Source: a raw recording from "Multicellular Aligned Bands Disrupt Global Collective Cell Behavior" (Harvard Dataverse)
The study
The authors confine primary pig aortic valve interstitial cells to microcontact-printed circular collagen islands, nominally 400 µm across, on polyacrylamide gels of about 20 kPa, and study how the cells behave as a group.

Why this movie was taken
It is one of a set of time-lapses of untreated islands, collected to follow single islands over about a day; it was not picked for a particular event. Cell type is inferred from the paper, as the files are unlabelled. Grey is phase contrast. Red is the authors' overlay, inferred to be propidium iodide (nuclei of dead cells), which the paper says was applied at the start; its brightness is uncalibrated and changes across the whole experiment, so fading does not show recovery or clearance. 50 frames; 30 min per frame (about 24.5 h in all) and about 1 µm per pixel are inferred, not recorded. Culture age at the start is unknown and no stimulus is recorded. The crop follows the island; black margins lie outside the camera field. Abrupt whole-frame focus or shading changes are artefacts. Grey was divided by each frame's median and shown at one fixed contrast.

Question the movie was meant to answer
How do the arrangement, shape and movement of the cells on a confined island change over about a day, if at all, and where do any red-marked nuclei lie?

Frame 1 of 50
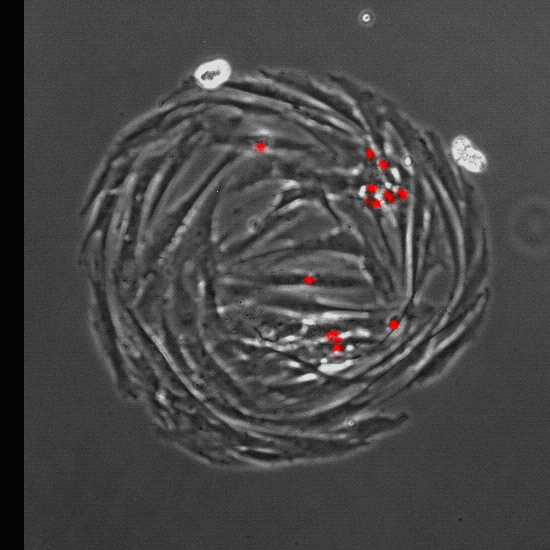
The cells are aortic valve interstitial cells, the fibroblast-like cells that build and maintain the collagen matrix of the valve leaflet. In general they grip matrix through integrins, pull on it with actomyosin and can activate into myofibroblasts. Here they adhere only to a collagen disc on a fairly stiff gel, so they share one confined, mechanically coupled sheet. Spindle cells align with their neighbours and along a boundary, and a disc cannot satisfy that everywhere; in other spindle-cell sheets on small discs this reproducibly leaves two defects in orientation (PMC8767198). The movie tests whether this order persists, rotates or reorganises, and where cells die.

The island, about 415 µm across, is already crowded and ordered. Several layers of long, thin cells wrap the rim circumferentially, while many broader core cells run straight across. The director field turns by half a circle around each of two points where core meets ring, one near the right core-ring corner and one left of the core, so two +1/2 defects already exist. About eleven nuclei carry the presumed propidium iodide signal, which enters cells whose membranes have failed. Most cluster with phase-bright material at the upper-right core-ring boundary or in the lower core, and one sits mid-core. Only the right-corner nucleus lies close (about 30 µm) to one of these defects, so misalignment alone does not account for the deaths; they came before filming, and tension or crowding is a guess. Two rounded, unlabelled cells at the edge are probably weakly attached or dividing. One frame cannot show movement.

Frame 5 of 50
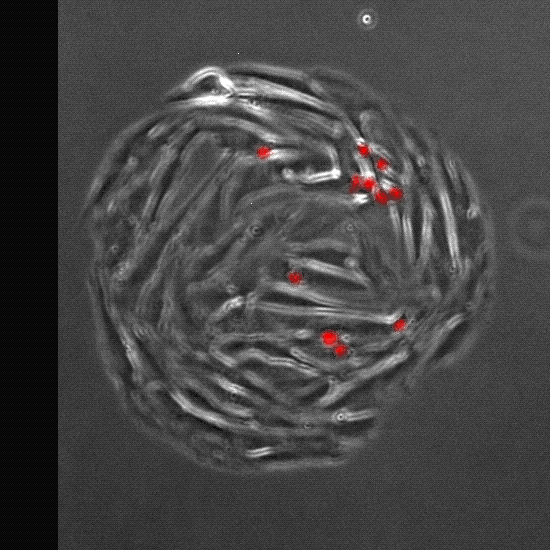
Over about two hours the sheet keeps its ring-and-core plan while individual cells remodel. The outermost cells slide anticlockwise at roughly 6 µm per hour past a core that shows no net turning. One rounded rim cell opens into an elongated, arched body and stays attached, which favours incomplete spreading over division because no daughter pair is visible. The other shrinks, then can no longer be identified by frame 3; it either spread into the rim or detached. At the lower edge, a projecting rim cell withdraws its tip by about 25 µm, leaving a notch, probably by releasing adhesions while actomyosin pulls the tail in.

The cell bordering the core loses its long, straight link to the dead nucleus at the core-ring corner, so that boundary loosens, although a focus shift weakens comparison of the fine core cells. In the upper core, an unmarked cell becomes a bright, convoluted body about 40 µm across in frame 4, then thin bodies lie there by frame 5, possibly a first, brief division. Dead nuclei shift by only about 15 µm or less in differing directions, probably carried by neighbours, so the interior does not rotate. No clearly new death site appears.

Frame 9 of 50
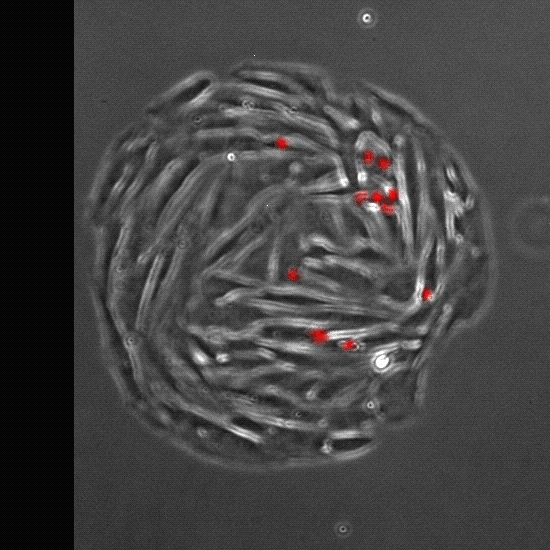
Live cells are now proliferating inside the confined sheet. A slender mid-core cell draws in, becomes a large, refractile oval by frame 7, and is replaced in frame 8 by two closely paired bodies that lengthen side by side by frame 9. This sequence supports mitosis and re-spreading, although chromosomes are not labelled. The daughters lie roughly along the mother's axis, so division adds crowding while largely keeping local alignment. A right-rim cell rounds in frame 8 and gives way to bright, irregular bodies, probably another division. A third cell, in the lower core-ring zone, turns refractile in frame 8 and is a small, unmarked sphere by frame 9, so division, detachment or early death remain possible.

The dead nucleus at the right corner travels about 40 µm, nearly all in the last hour, probably dragged by neighbours bending into the ring. It moves anticlockwise, as do the outermost cells, at roughly 7–8 µm per hour. The upper nucleus, further in, ends about 20 µm the other way and the lower pair separates to about 30 µm, so only the rim circulates, not the whole island. The marked set stays at about eleven. The arched rim cell straightens along the edge.

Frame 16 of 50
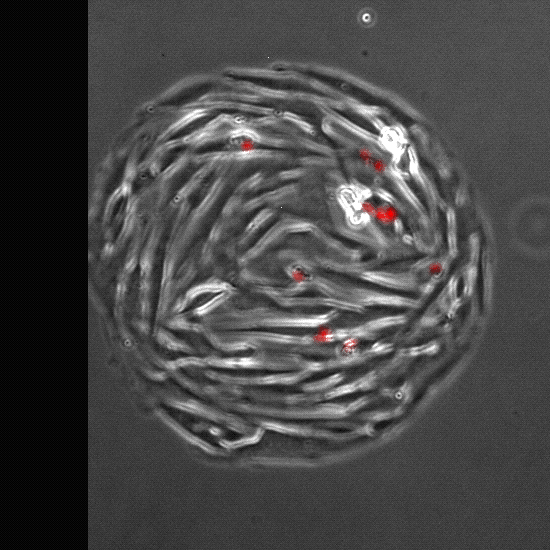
Proliferation now becomes frequent across the sheet. A lower-rim cell is a convoluted pair by frame 11, several others round by frames 12–13, and near the upper-right dead cluster a cell becomes an oval in frame 15 and paired, convoluted bodies in frame 16; a neighbour at the inner rim does the same. A lower-left cell is round in frame 13 and a touching pair in frame 14, and short, slender bodies lie there in frame 15. These sequences support mitosis and re-spreading. Just above, a separate cell swells into a lens by frame 16, probably entering mitosis. By contrast, the small rounded lower core-ring cell stays round for about 3 h, then disappears without visible daughters, favouring detachment or death.

The core also reorganises: straight, converging cells bend into arcs around the mid-core dead nucleus by frames 14–16, probably as crowding and contact guidance extend the rim's curvature inward. Lower cells remain straight. The two points where orientation is undefined move outward, toward the left and right rim. The rim refills its lower-right notch.

The upper dead nucleus is displaced about 45 µm anticlockwise between frames 11 and 13; the right one shifts about 25 µm in the same sense, as the rim cells do at roughly 5 µm per hour. The others barely move, so the core does not turn with the rim. No new marked site appears, but later deaths might go unstained.

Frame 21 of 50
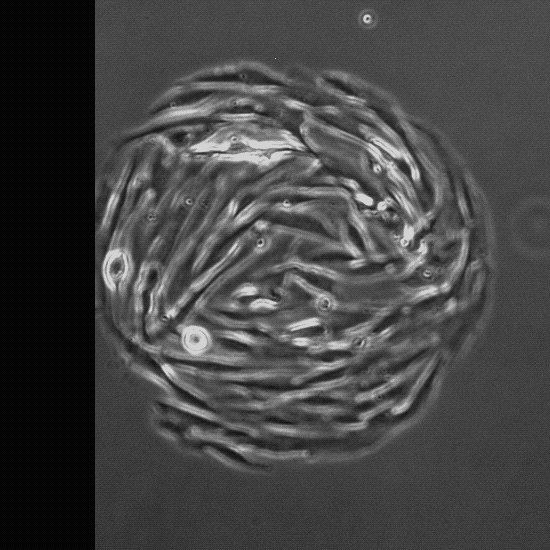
Mitosis continues in quick succession in both rim and core, so confinement has not stopped proliferation. The clearest case is an upper-left cell that rounds in frames 17–18, becomes touching paired bodies in frame 19 and flattens by frame 21. A lower-left rim cell, round in frame 17, is paired in frame 18, and a lower-right cell rounds in frame 18 and gives separated bodies in frame 19. The lens-shaped left-core cell rounds fully in frame 17 and re-spreads in frame 18, and more cells are round at the end.

The arcs in the core sharpen into nested, angular arches, one limb running straight toward the lower-left rim and the other bending down beside the dead cluster. Lower cells stay straight, so misfit persists. Probably rounding and re-spreading let neighbours realign.

Until the marker fades, the upper nucleus drifts about 25 µm clockwise by frame 19 while the right one moves about 20 µm anticlockwise, with the outermost cells, so the rim slides past an interior that does not follow it. The marker's absence by frame 21 shows neither clearance nor recovery; phase-bright remnants persist at the right cluster.

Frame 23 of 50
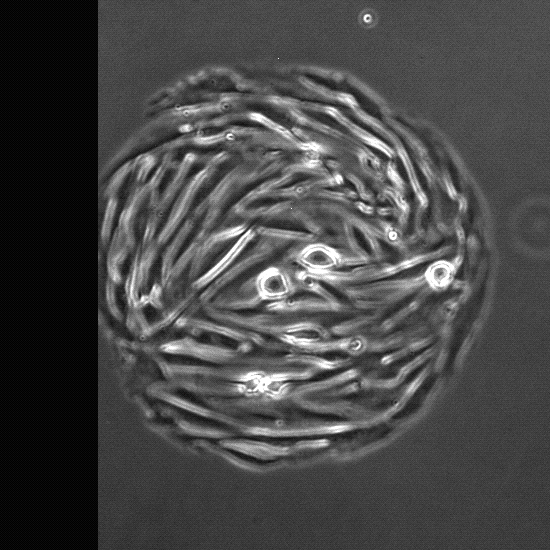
Division comes in a burst: three cells reach the paired-daughter stage within an hour, and three more are entering rounding. The left-rim cell and the lower-left core cell, both rounded in frame 21, are touching pairs in frame 22, and by frame 23 both sites hold only elongated bodies. A lower-core cell swells in frame 22 and is paired by frame 23. These daughters lie roughly along the local cell direction, so each division probably adds crowding without erasing alignment. Two mid-core cells and one at the right core-ring junction round up within about 30 min; mitosis is likely, but no daughters are visible yet.

Elsewhere the bright upper-left cells thin into spindles that rejoin the ring. The core's angular arch keeps its apex, and its straight limb still runs to the lower-left rim, where upright and transverse cells meet at a sharp angle. The orientation boundary therefore outlasts nearby divisions. The rim goes on sliding anticlockwise, but the core does not turn with it. Without visible marker, new deaths cannot be placed.

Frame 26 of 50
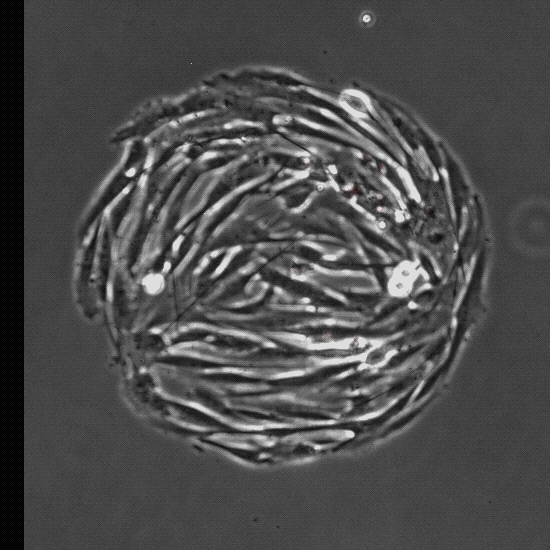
The division burst reaches the arch itself, so even a cell forming the core's orientation boundary can let go and divide. The straight-limb cell is drawn up into a round body by frame 24, and by frame 25 slender parallel bodies lie there, probably its re-spread daughters. The lower mid-core cell gives a convoluted pair in frame 24; its site then holds a bent, hooked cell, so re-spreading does not always restore straight alignment. At the right junction, a second cell rounds beside the first and forms a touching pair in frame 25, set steeply across the nearby core cells; both stay round through frame 26. Two more unmarked cells have rounded, one left of the core and one in the upper-right rim.

The marker is faintly visible again in the upper-right cluster, mid-core and lower core, consistent with the old dead nuclei persisting rather than new deaths. Lower cells stay straight. The extra left rim is newly in view, not expansion.

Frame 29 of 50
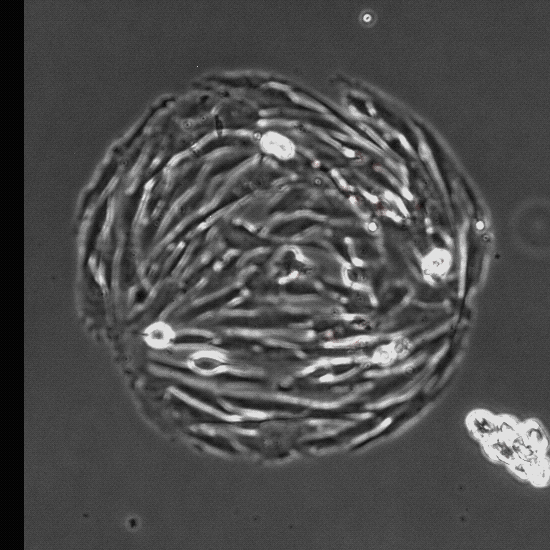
Mitosis keeps moving from site to site without dissolving the sheet. A spindle cell in the lower-right core swells in frame 26, rounds in frame 27, is paired in frame 28, then lies as separating, flattening bodies along the local cell axis in frame 29. A neighbour is round in frame 28 and slender bodies replace it in frame 29. The upper-right rim cell rounds, then gives way to thin bodies beside a notch in the edge, probably because rounding and re-spreading opened it. An upper inner-rim cell is a sphere in frame 28 and an oval with two dark centres in frame 29, as expected for a cell splitting but not yet two daughters; two lower-left cells are rounding. A convoluted right-rim cell with a dark, granular fringe could be dividing or blebbing toward death.

The right junction pair re-spreads by frame 27. Nearby core cells then curve and stand upright across formerly transverse neighbours, so misfit gathers there while the upper-left arcs and straight lower cells persist. Marked nuclei keep to known sites. The refractile clump outside probably drifted in, since no matching gap appears.

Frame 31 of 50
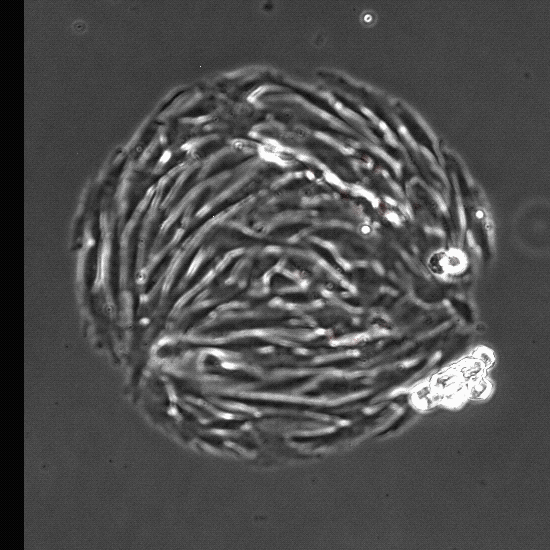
Three mitoses finish almost together while the ring's right side comes apart. The upper inner-rim cell is a clear touching pair in frame 30, as are both lower-left cells. By frame 31 all three sites hold flattening bodies, so re-adhesion begins within about 30 min. The upper daughters stretch along the ring.

The convoluted right-rim cell behaves differently: it becomes a bright sphere pressed against a dark, granular body, with no matching daughter and no re-spreading by frame 31. The granular body suggests a dying cell beside a rounded one; absent marker cannot exclude death. Just below, a long rim cell loses its straight lower end and the edge indents, probably as adhesions release under tension.

Upright cells right of mid-core give way to oblique ones continuing the arch's descending limb, so some misfit there eases. The outside clump touches the lower-right rim in frame 30, then swings about that end to lie alongside, suggesting attachment at one end.

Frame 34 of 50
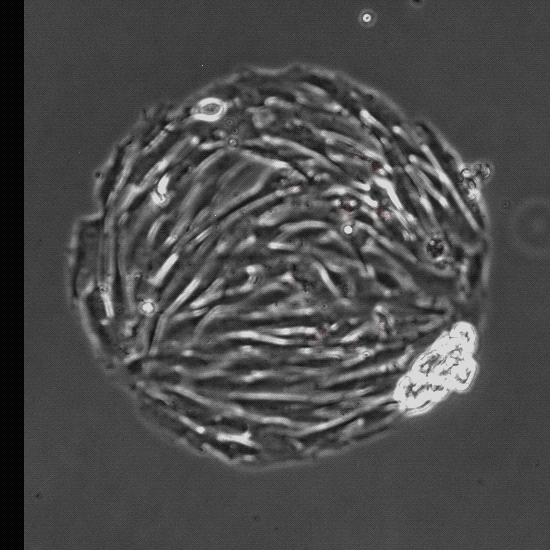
The division products settle back into the sheet, and the right rim begins to close. The upper inner-rim and lower-left daughters have thinned into spindles by frame 32, lying along the ring and the transverse core cells respectively. On the right, the bright sphere turns angular in frame 32, as if regaining anchors, and is gone by frame 33, while its granular partner persists as a dark, compact ball. The partner is therefore the likelier dying cell; the bright one may have re-spread or detached. A thin cell then spans much of the notch below.

On the left, between frames 33 and 34, a step opens at the upper end of the outermost layer. That layer may be releasing adhesions there or slipping along the edge, as the rim generally slides anticlockwise. An upper-left rim cell has just swollen into an oval, likely entering mitosis. A hooked scrap, absent in frame 32, lands on the upper-right edge in frame 33, so it came from the medium.

Lower core cells now run between two meeting points, one at the lower-left rim and one at the right, beneath the arches, and the +1/2 defects lie there, more than four-fifths of the way out. Marked nuclei keep their known sites. The outside clump swings further against the rim.

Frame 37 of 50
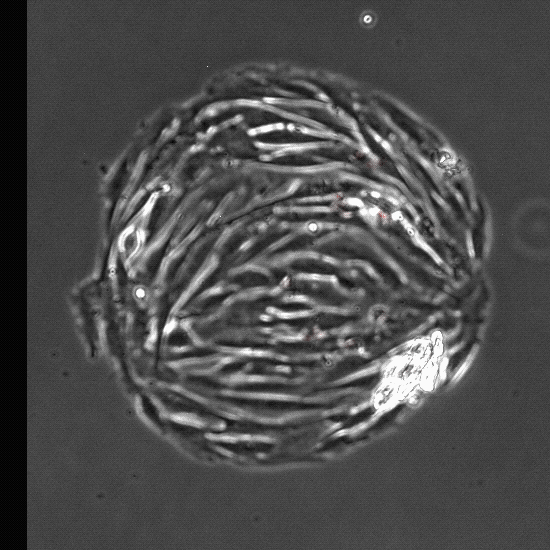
The core's arches round off as cells realign around its persistent endpoints. The sharp upper-left apex gives way to long cells curving across it, while steep, kinked cells right of mid-core become transverse by frame 37. Arches and straight lower cells still converge at the right, suggesting misfit is being smoothed between the meeting points rather than removed.

Division probably contributes: the upper-left oval becomes convoluted in frame 35, then slender bodies replace it. A cell beside the upper-right dead cluster rounds in frame 35 and yields elongated, beaded bodies by frame 37; mitosis is likely, though debris obscures daughters. A left inner-rim cell has newly swollen while keeping a long process. The dark, granular ball loses its round outline, fitting breakdown or compression of a dying cell.

On the left, the upper end of the outermost layer moves about 55 µm down the edge, leaving only a short, projecting tab. This is the rim's anticlockwise direction, so the layer is probably sliding along the boundary as well as shortening. The clump moves inward, exposing rim cells outside it, probably pulled over the sheet by cells gripping it. Marked core nuclei barely move, so the interior does not turn with the rim.

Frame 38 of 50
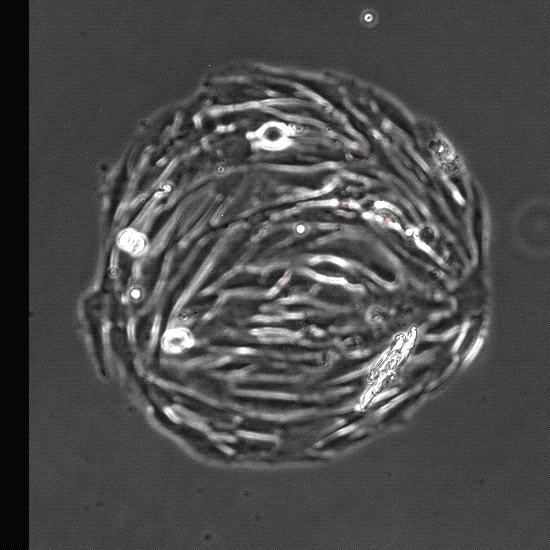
Another set of cells lets go to divide, including one at an endpoint of the core's arches. The swollen left inner-rim cell, which kept a long process, is now a full sphere. An upper inner-rim cell draws into a pointed oval with its ends still attached, and the angular cell at the lower-left meeting point becomes compact and round. All three are unmarked and probably entering mitosis, though no daughters are visible yet. The arches and the straight lower cells still converge around the rounded endpoint cell, so the misfit there does not depend on one cell's shape.

In the mid-core, a straight, kinked cell now bends obliquely beneath an arched neighbour that hooks back before reaching the right meeting point, so smoothing is uneven. Beside the upper-right dead cluster, the beaded bodies thin along the arch. Dead nuclei barely move.

The refractile clump narrows abruptly and uncovers intact spindles. It probably tipped or folded, perhaps under cell traction, and may be debris rather than cells.

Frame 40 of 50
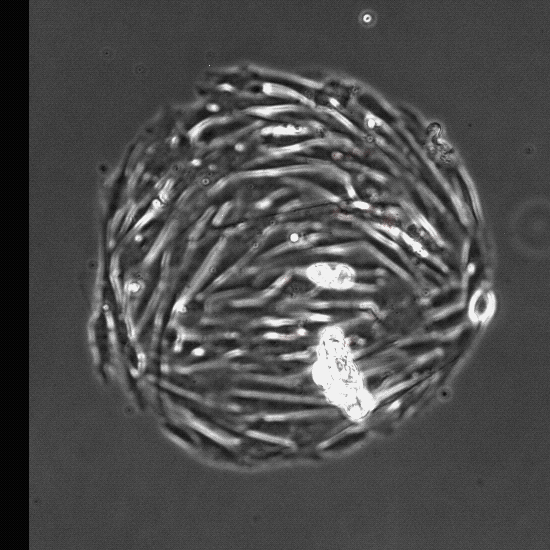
Mitosis now takes in the hooked mid-core cell that kept the arches from smoothing. It draws into a round body by frame 39 and is a touching pair by frame 40, lined up along its transverse neighbours. The hook is gone, and long, straight cells form the arch's descending limb to the right meeting point, so rounding probably let neighbours realign while the convergence itself survives. At that same end, a rim spindle rounds progressively into an open-centred sphere bulging from the edge, probably entering mitosis.

The left inner-rim sphere opens into curved bodies by frame 39, and the upper one, still round then, gives way to a beaded body lying along the ring, both consistent with division although no clean pair is visible. The lower-left endpoint cell instead becomes small granular pieces, leaving division or blebbing death open.

The clump swings about 50° around its lower end and broadens, suggesting an anchored, flattened mass turning over. Faintly marked nuclei keep to known sites.

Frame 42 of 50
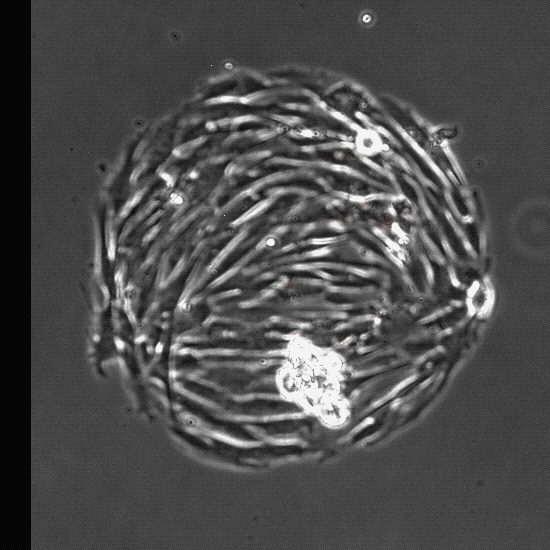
The mid-core division finishes and its daughters are quickly taken back into the arches. The touching pair is gone by frame 41, replaced by slender bodies, one slightly oblique. By frame 42 long cells arc smoothly across the site, so the daughters probably took their direction from neighbours through contact guidance. The arches and straight lower cells still converge toward the right rim, so realignment has not removed that endpoint.

The rounded rim cell there elongates along the edge in frame 41, then becomes compact and angular with a bright inner lobe. This could be division or partial re-spreading, as no clean daughter pair is visible. In the upper-right inner rim, another unmarked cell rounds fully by frame 42, probably entering mitosis.

The clump moves about 30 µm along the lower sheet and turns its broad, lobed face to view without breaking up, so it is a cohesive plate, either a raft of detached cells or debris. Faint marked nuclei remain at known sites while outermost cells slide anticlockwise, at roughly 9 µm per hour, so again only the rim circulates.

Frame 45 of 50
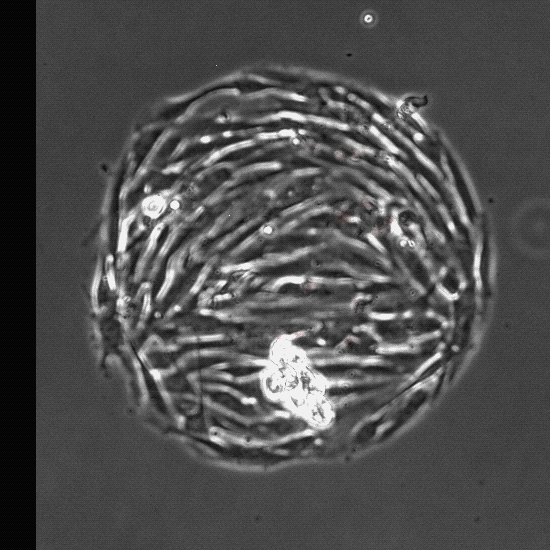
The right endpoint loses its rounded cell as neighbours restore a continuous rim. That cell becomes angular in frame 43, drawn out by several processes, and by frame 45 only a cupped body remains around a gap, bordered outside by a long, smooth rim cell. Re-spreading is likely; division remains unproven. Core cells still meet the inner rim there, so the misfit outlasts its occupant.

The rounded upper-right cell is gone by frame 43, when a broad, refractile body lies nearer the dead cluster. Elongated bodies follow along the arch, suggesting mitosis, but whether this is the same cell is uncertain. An upper-left inner-rim cell is newly round.

The hooked, granular scrap on the upper-right edge moves steadily anticlockwise by about 45 µm while marked core nuclei barely shift. Rim cells slide the same way more slowly, at roughly 6 µm per hour, so they probably carry it and it may also be passed from cell to cell. In mid-core, a long cell now arches over the dead nucleus, so remains do not block realignment.

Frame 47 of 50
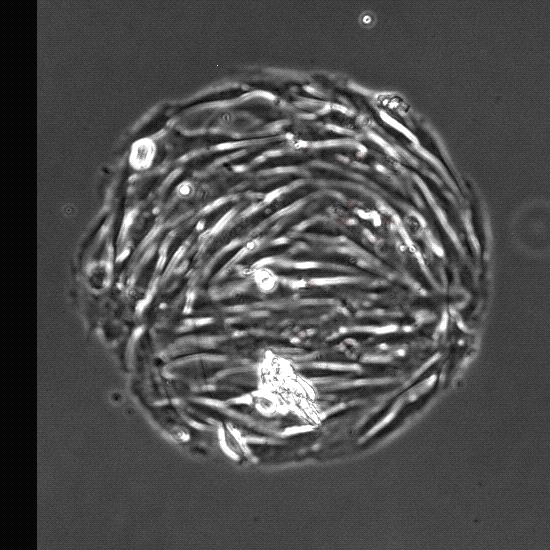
Mitosis continues among both core and rim cells near the end of the day. The fastest case is in the right lower core: ordinary transverse spindles in frame 45, a bright, paired, convoluted body in frame 46, and slender bodies along the local axis by frame 47. A mid-core cell rounds in frame 46 and is still round, without daughters. The upper-left inner-rim sphere is gone by frame 46, its fate unclear, while a looped cell farther up the rim compacts into a sphere, probably entering mitosis.

A left-rim cell also rounds in frame 46, then leaves a dark, granular body, so death remains possible. Around it the edge reaches outward by about 15 µm, refilling the indented left rim.

At the right endpoint the cupped body disappears and cells converge sharply from above, below and the core, so the misfit tightens rather than resolves. The hooked scrap travels another 20 µm or so anticlockwise along the rim. Marked nuclei keep to known sites. The clump narrows in frame 46 and broadens again in frame 47, as a plate tipping on edge would.

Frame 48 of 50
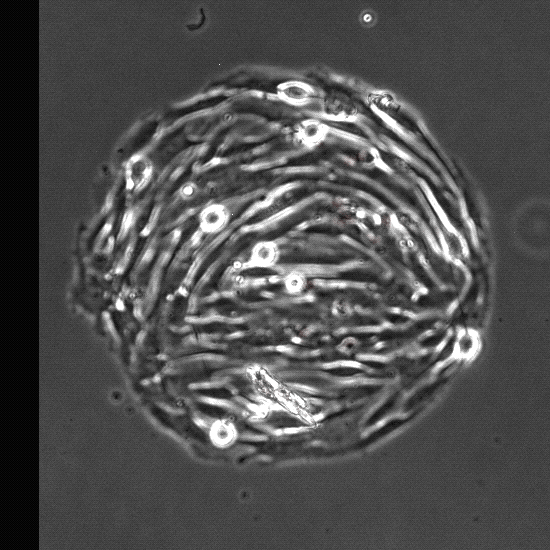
Rounding sweeps the sheet: about six cells newly stand as refractile, unmarked bodies in rim and core, the largest such set so far. Mitosis is likely for most, since each replaces spindles in one interval, but no touching daughters are visible. At the lower-left rim, a forked cell is apparently drawn into a sphere.

The mid-core rounded cell is replaced by two separated spheres of unequal size, which could be daughters or neighbours rounding independently. The upper-left sphere flattens into an open, tapered body, suggesting re-adhesion. A dark, granular patch appears in the upper rim, possibly a dying cell or debris.

Despite this, the arches and straight lower cells persist, so the remaining anchored cells hold the order. The tight right endpoint loosens into a kinked cell above a rounded one. The hooked scrap slides another 10 µm or so anticlockwise.

The clump narrows to a thin, straight rod within one interval, which fits a stiff plate turning edge-on better than a soft cell aggregate.

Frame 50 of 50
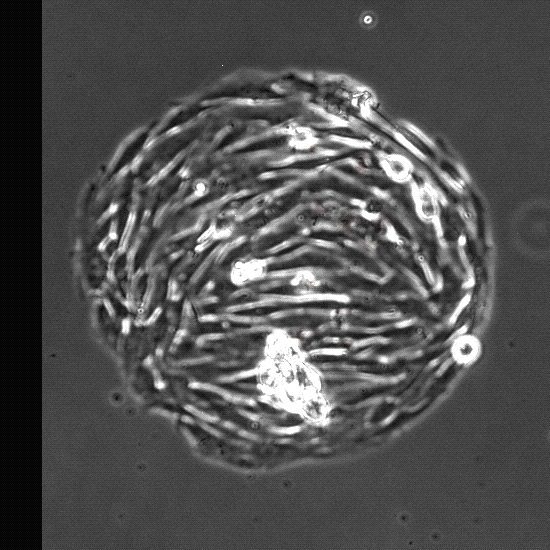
The rounding wave resolves quickly and the sheet takes its cells back, so order survives even this burst of division. The clearest mitosis is in the left core: its sphere becomes a touching pair by frame 49, set across the arch limb, and by frame 50 slender bodies lie along that limb, probably turned by contact guidance. The lower-left sphere and uppermost rim cell flatten without a clean pair. In mid-core, one body respreads beside the dead nucleus while its neighbour stays lobed, either dividing or blebbing. The right-rim cell is still a sphere after an hour, so mitosis or detachment remains possible. Upper-right cells also round, one in frame 49 and two standing at frame 50.

The left rim withdraws part of its recent outgrowth, while the hooked scrap slides about 17 µm farther anticlockwise. Faint marked nuclei stay at their known inner sites.

Over the day, the cells keep remodelling locally: arches have spread through the upper core, straight cells persist below, and misfit remains where they meet the rim. The island does not rotate as one body: its outermost cells have circulated anticlockwise at about 7 µm per hour, roughly a sixth of a turn, around a core with no net turning.

